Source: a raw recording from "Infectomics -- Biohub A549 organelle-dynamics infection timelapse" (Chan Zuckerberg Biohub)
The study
Live A549 human lung adenocarcinoma cells carrying fluorescent reporters are imaged in 3D over time on Mantis, a correlative label-free and light-sheet microscope. With this marker the archive holds 45 Zika fields (MOI 5, five wells) and 9 uninfected fields (one well).

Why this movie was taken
It is one field of a collection made to follow organelles during infection; it was not chosen for what it shows and may be uneventful. Here Zika virus was added at MOI 5. Left panel: fluorescence, green = SEC61B (endoplasmic reticulum), magenta = pAL17 (viral infection reporter). From general knowledge, not the record, such sensors are anchored in the ER and move into the nucleus once cut by the viral protease. Right panel: label-free phase of the same field, one plane. 57 frames, 30 min apart, 5 h to 33 h after infection (taking the archive's hours post perturbation as the first frame); 0.260 µm per pixel. Nine frames are empty and shown black. Fluorescence is a projection that may not span the whole cell depth, shown at gamma 0.7; the brightest parts can saturate. Bleaching, drift and focus are uncorrected.

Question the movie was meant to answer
Do the ER marker, the infection reporter and cell shape change over time after Zika virus is added, and if so when and in which cells?

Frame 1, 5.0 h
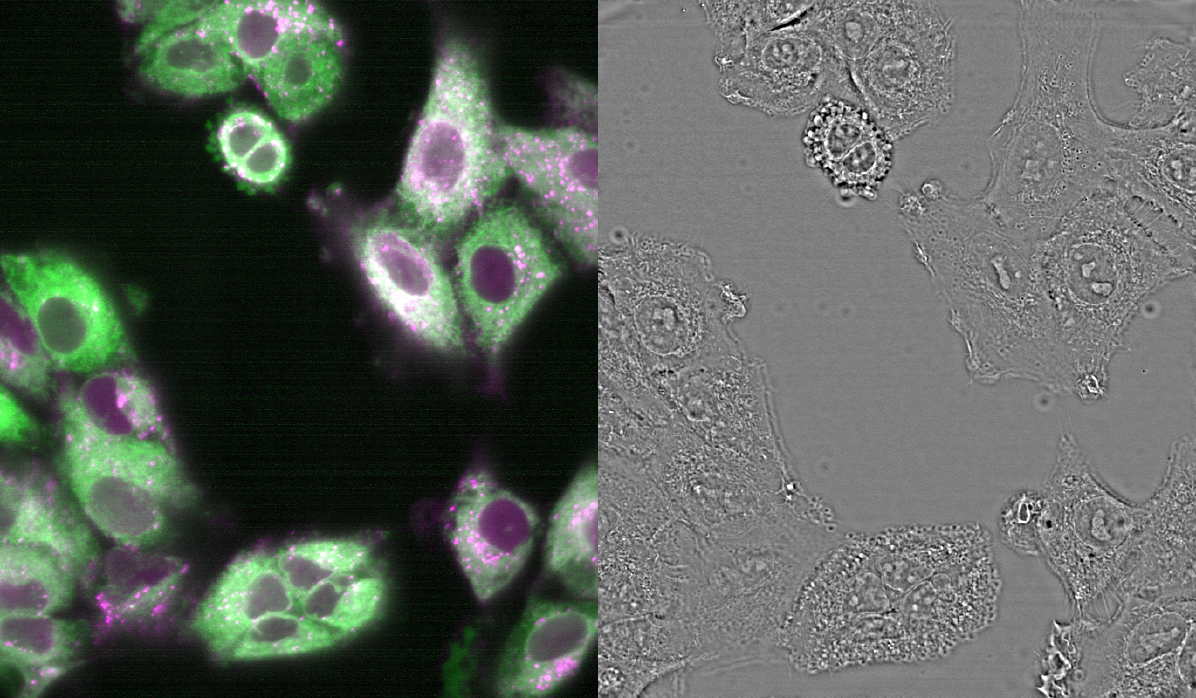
These A549 lung epithelial cells grow as flat, spread islands. SEC61B, part of the translocon that threads new proteins into the ER, marks the membrane that Zika virus will use: the viral polyprotein is made and cut there, and in other work flaviviruses fold ER membrane into replication compartments that can gather beside the nucleus. The pAL17 sensor should stay on the ER until viral protease frees it to enter nuclei, so the test is whether nuclear signal rises within individual cells, and whether ER and shape change with it.

At 5 h most cells look structurally intact, with ER filling the cytoplasm and outlining nuclei, and nucleoli clear in phase. SEC61B level varies widely between neighbours, probably from uneven expression. pAL17 lies in the cytoplasm and in bright puncta, perhaps lysosomes or aggregates, yet several nuclei already carry it above their SEC61B signal. Little protease is expected this early, so this is probably baseline leakage, though early cleavage cannot be excluded; each cell needs its own baseline. One compact, blebbed body holds two nuclei split by an ER-rich partition, either a pair finishing division or stressed cells. A granular cluster below packs several nuclei between similar partitions. Neither can yet be attributed to virus.

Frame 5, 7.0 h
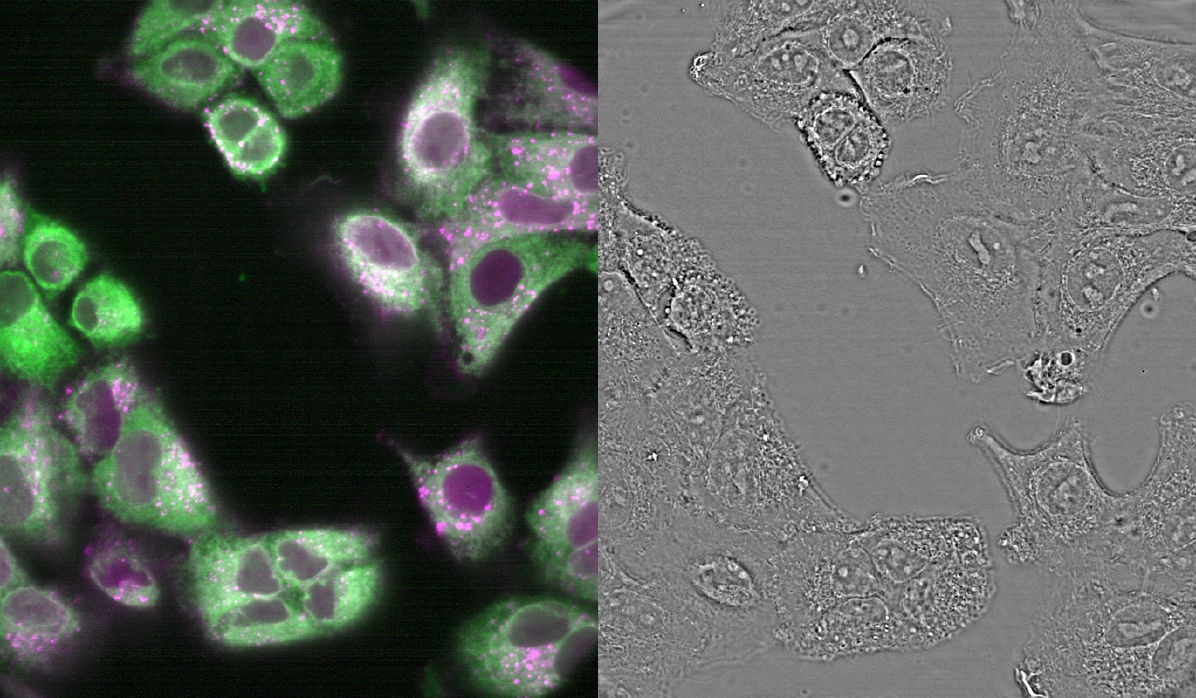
The cells are still cycling normally at 7 h: in the left-hand island, a cell rich in SEC61B goes through mitosis. It is spread with a clear nucleus at 6.0 h and rounded at 6.5 h, tethered by fine retraction fibres, with ER through most of its volume and no ordinary nuclear outline. By 7.0 h it is two small cells, each with an ER-bounded nucleus, so the nuclear envelopes have probably re-formed around the separated chromosomes. Zika has not blocked division in this cell, whose infection status is unknown.

The compact two-nucleus body smooths briefly and then blebs again, but has not spread in two hours, making a simple late division less likely.

pAL17 shows no clear step into nuclei. Puncta become more prominent beside the nucleus of a cell below the division, probably sensor in lysosomes or aggregates rather than cleavage. The lone cell's nucleus looks slightly brighter, too little to call protease activity.

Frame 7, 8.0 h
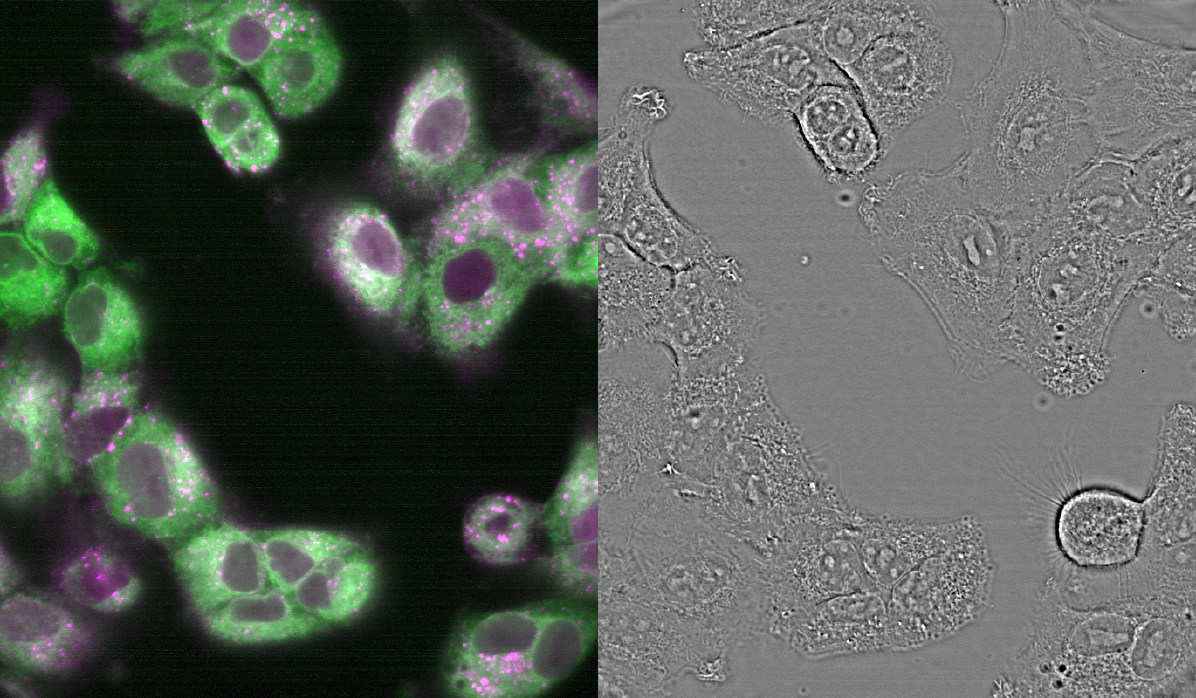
The lone pAL17-rich cell has probably entered mitosis. It is still spread with an intact nucleus at 7.5 h, but by 8.0 h it is a smooth sphere anchored by radiating retraction fibres. Its large nuclear pool of pAL17 is gone, as expected if nuclear envelope breakdown lets that pool mix with the cytoplasm. SEC61B and sensor puncta now surround a dark, ring-like zone with signal at its centre, possibly chromosomes seen end-on and excluding ER. Death or viral rounding is less likely without blebbing, but division must confirm this. Its nuclear sensor had climbed steadily, by about half between 5.0 and 7.5 h, while the nucleus widened slightly rather than shrank, so concentration before rounding does not explain the rise; early cleavage or increasing leakage before mitosis remains possible.

The earlier division has succeeded: both daughters spread again within an hour, and the lower one's nucleus enlarges as ER extends around it. The compact two-nucleus body loses most of its blebs and shows clear nucleoli, arguing against progressive death, though it has smoothed before. No nucleus elsewhere gains pAL17 convincingly.

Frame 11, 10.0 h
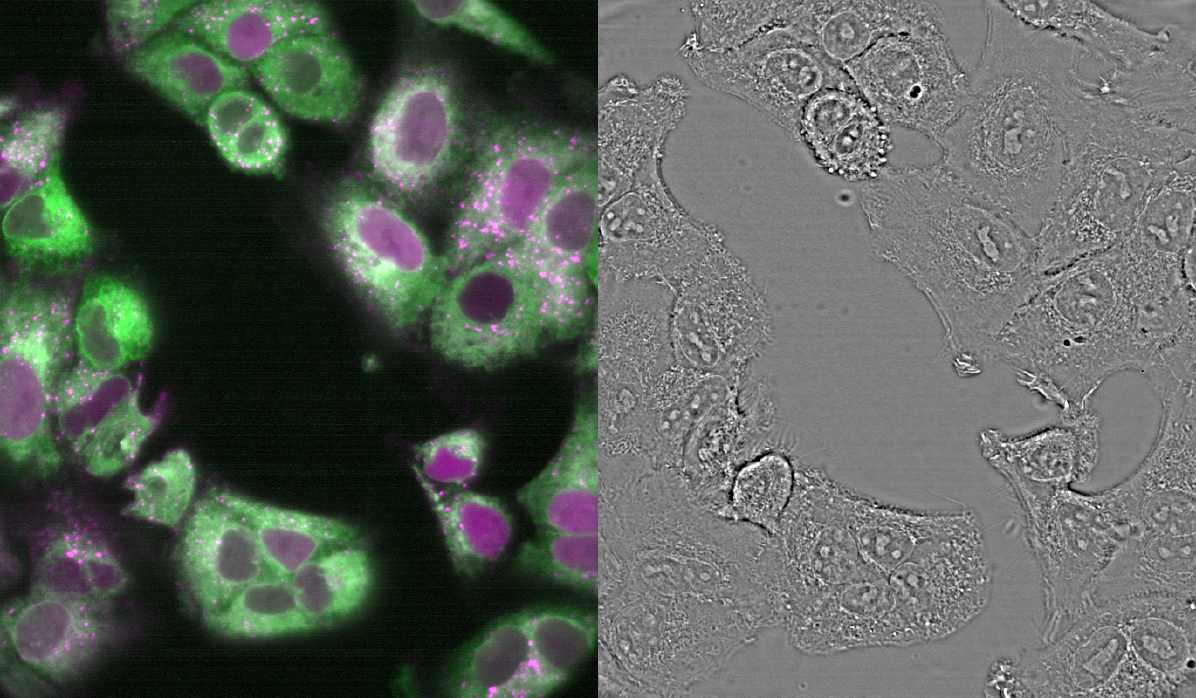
The lone cell's rounding was mitosis: by 8.5 h it is two daughters still joined by fine strands, and both have begun to respread by 10.0 h. Their nuclei then fill strongly with pAL17, which fits re-import of the mother's existing nuclear pool into small new nuclei, so this rise alone is not evidence of cleavage.

A second cell, beside the multinucleate cluster, also divides. Its nucleus is intact at 8.5 h; by 9.5 h the nuclear outline and nuclear pAL17 are lost and an irregular ER-free zone, probably chromosomes, lies in a cell that is still fairly flat. At 10.0 h it is two cell bodies.

More relevant to Zika, pAL17 has risen modestly in several nuclei that did not divide: one at the left edge, one in the top island and two in the right-hand group. SEC61B-rich neighbours stay low, so a global exposure shift is unlikely. Early protease activity is possible, but focus or slow leakage could contribute. The two-nucleus body blebs again without collapsing.

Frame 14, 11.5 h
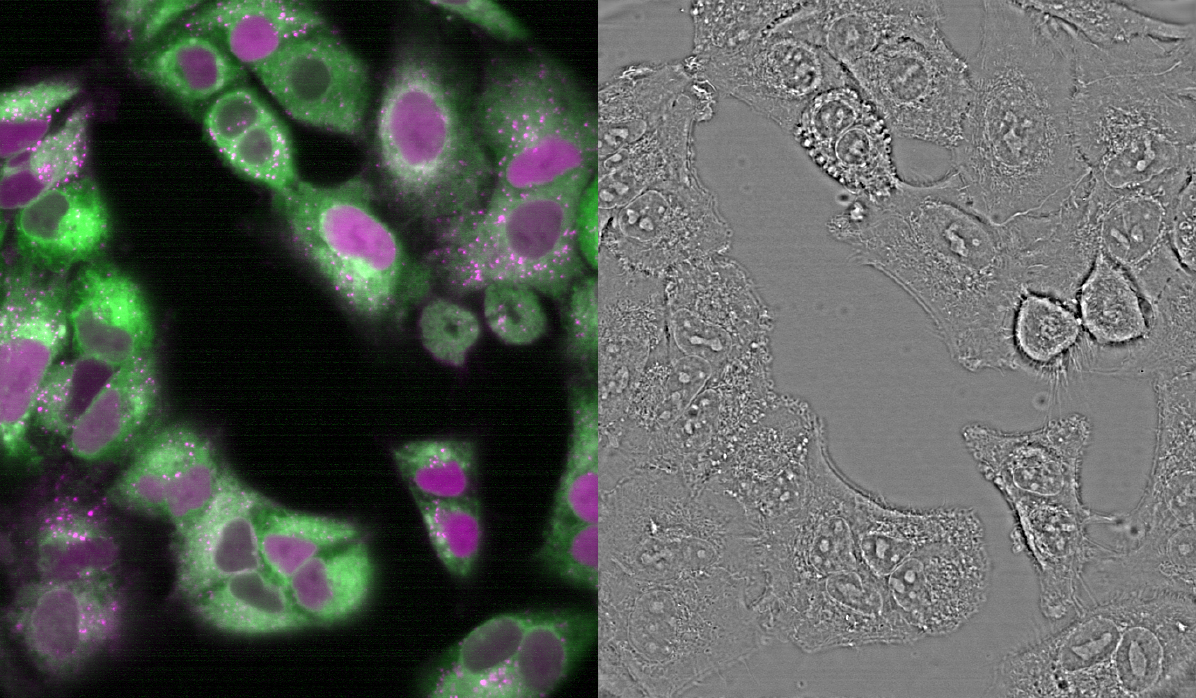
ER packing appears first in the two SEC61B-rich sisters of the left island. By 11.0-11.5 h their ER gathers on one side of the nucleus and flattens it, although their nuclear sensor is still modest. Zika is known to concentrate ER beside the nucleus in other cells (PMC10754076), but strong SEC61B expression could also favour crowding.

A third cell divides, in the right-hand group, and it had one of the lowest nuclear pAL17 levels nearby. Its nucleus is round and intact at 10.5 h; by 11.0 h its outline is lost, the sensor has mixed into the cytoplasm, and an irregular ER-free zone, probably chromosomes, lies in a still-flat cell. By 11.5 h two rounded daughters touch at a narrow point, each with ER around a small dark centre, probably chromatin before the nuclei expand. They offer a low-sensor comparison for post-mitotic re-import.

The modest pAL17 rise persists in undivided nuclei of the right-hand group, compatible with slow protease cleavage but still not a sharp switch. In the granular cluster, the two right-hand nuclei now exceed the two left-hand ones. A shared cytoplasm should tend to equalise freed sensor, so these are probably separate packed cells rather than one syncytium.

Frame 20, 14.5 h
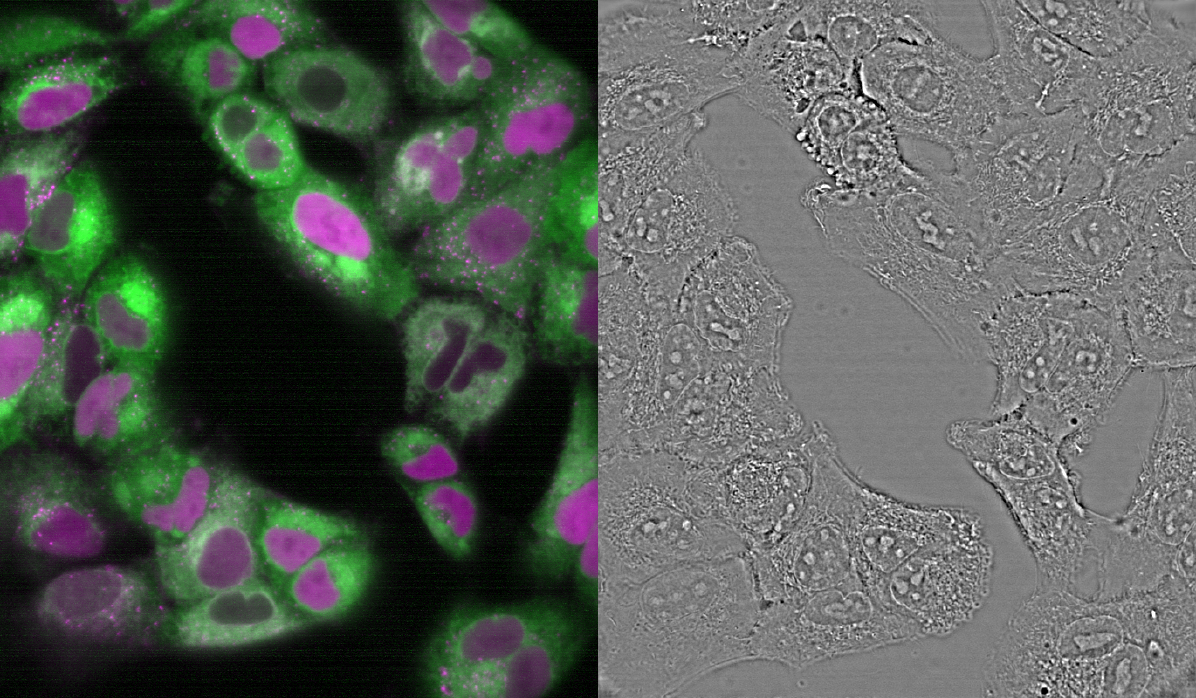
PAL17 is now separating undivided cells. In the central cell, nuclear sensor climbs steadily while SEC61B packs into a dense patch against the nucleus. That pairing fits viral cleavage plus ER remodelling, though juxtanuclear ER also varies without infection. In the granular cluster, the upper-left nucleus fills while the one below stays low, so these too are probably separate cells. A SEC61B-rich cell in the top island keeps a dark nucleus, which argues against a uniform exposure change.

The low-sensor division supplies the useful comparison: its daughters' nuclei re-form by 12.0 h and remain low through 14.5 h, so mitosis alone does not load nuclei. They become elongated and indented, lying side by side in apparently continuous ER; tight contact or failed cytokinesis could explain this.

A fourth cell, already sensor-rich, divides between 12.0 and 13.0 h. Its daughters re-import pAL17 by 13.5 h, but their nuclei become lobed by 14.5 h, perhaps from chromosome missegregation or distorted envelope reassembly. Viral involvement is unproven.

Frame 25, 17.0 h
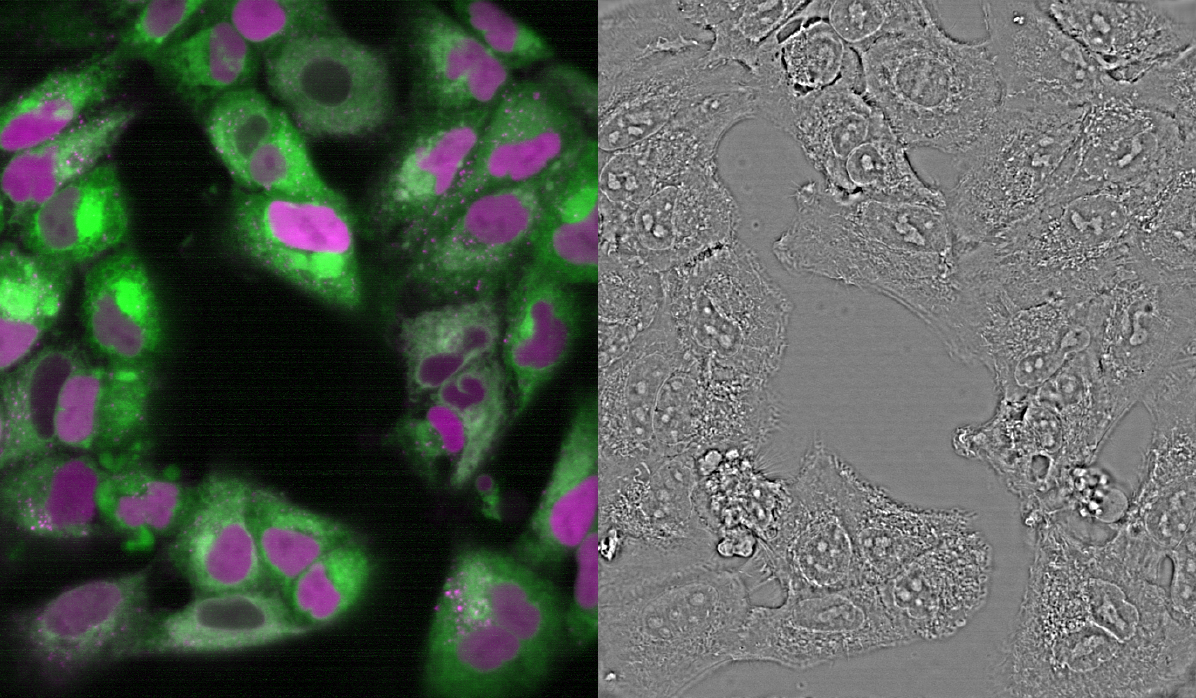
Cell death has begun, and both victims are recently divided cells. The lower daughter of the lone cell is spread at 14.5 h and a cluster of blebs by 15.0 h, with SEC61B and pAL17 broken into fragments, which fits apoptosis. By 16.0 h it is a swollen sphere, and it then fades to a pale remnant, probably secondary necrosis as its membrane fails. Its sister survives with a similarly loaded nucleus, so nuclear pAL17 alone does not predict death. At 17.0 h a second cell, the daughter of the 10 h division that lies left of the granular cluster, contracts and blebs. Its collapse is sudden but had a slower prelude: from 15.0 h its ER collects into rounded lumps while it stays flat with an intact, bent nucleus. Its sister's ER forms similar lumps without collapsing. Virus is a plausible cause, but stress after division or from imaging remains possible.

In the central cell the ER patch broadens as the sensor-filled nucleus becomes indented. The two SEC61B-rich left-island sisters hold equally dense, nucleus-denting patches with only modest nuclear sensor, so ER packing and sensor release are not tightly coupled. The low-sensor daughters' nuclei curl further. The two-nucleus body loses its blebs and flattens; its unequal nuclear sensor suggests two cells.

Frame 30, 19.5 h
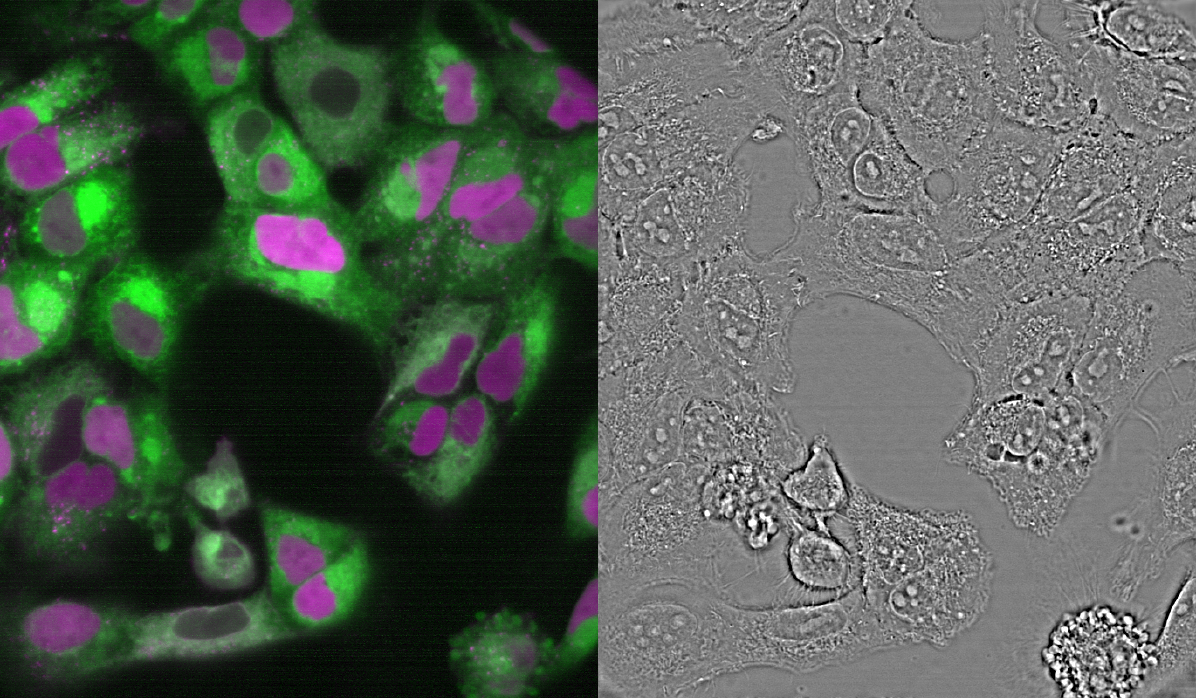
Nuclear sensor release still does not stop the cell cycle. The upper-left cell of the granular cluster, whose nucleus had filled with pAL17, has an intact nucleus at 18.5 h. By 19.0 h it has retracted and its nuclear sensor has mixed into the cytoplasm around an ER-free zone, fitting nuclear envelope breakdown. By 19.5 h it is two small bodies with little nuclear re-import yet.

Death continues independently. The cell blebbing at 17.0 h loses its nuclear pAL17 by 17.5 h as its ER becomes vesicle-like lumps, which fits apoptosis. The two-nucleus cell below the right-hand group is still flat at 19.0 h with dimmer nuclei, then a blebbing sphere at 19.5 h. Its sensor was only moderate, whereas the sensor-rich central cell keeps its ER patch and survives, so the brightest nucleus is not the first to be lost.

The low-sensor daughters now start to release sensor. Their nuclei held a flat, low level from re-formation to about 16.5 h, then rise together by roughly half between 17.0 and 19.5 h as their curled outlines relax to smoother ovals. Nuclei in uninfected fields do not brighten over these hours, so delayed viral cleavage is more likely than leakage. The matched timing suggests that the sisters share an infection state. The relaxation favours reversible deformation over lasting envelope damage.

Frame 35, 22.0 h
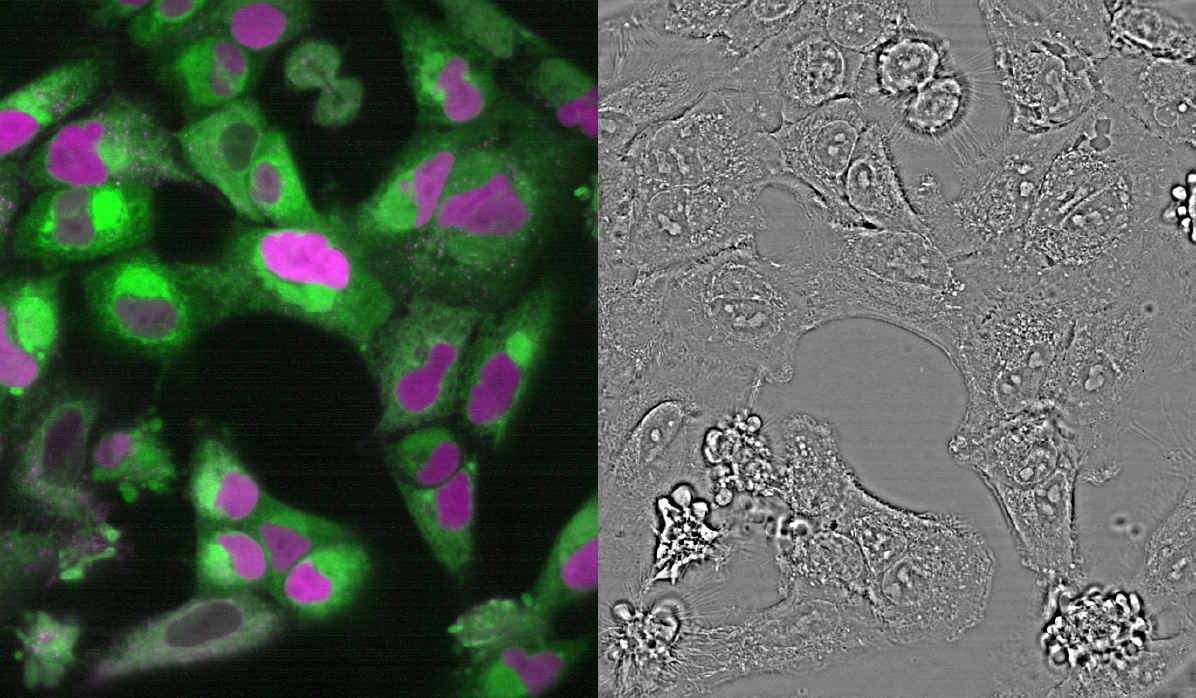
Death and division now run side by side, and the deaths cluster among sensor-positive cells. In the granular cluster's left group, one cell is flat at 20.0 h, blebs at 20.5 h, and by 21.0 h its pAL17-filled nucleus is in pieces, which fits apoptosis. Its neighbour, whose sister died at 17.0 h and whose ER had long been in rounded lumps, shrinks and blebs by 22.0 h. So do the moderately labelled cell at the lower left and a cell with packed ER at the right edge. Two low-sensor cells touching the dying group keep intact nuclei, although the brightest, central cell also survives; viral damage is plausible, and local spread of stress is an alternative.

Clear, SEC61B-poor chambers separated by thin strands open along the margins of the right-hand cells at 20.5 h, enlarge to 21.5 h and mostly close by 22.0 h without killing those cells at once. They may be swollen vacuoles or gaps opened as neighbours retract.

The dark-nucleus cell of the top island divides: its nuclear outline goes by 21.5 h and two daughters joined by a narrow bridge stand there at 22.0 h. The granular-cluster daughters had re-imported sensor by 20.0 h and then spread, confirming a successful mitosis.

Dense ER patches persist and still dent nuclei without a matching sensor rise, and one in the right-hand group becomes more compact.

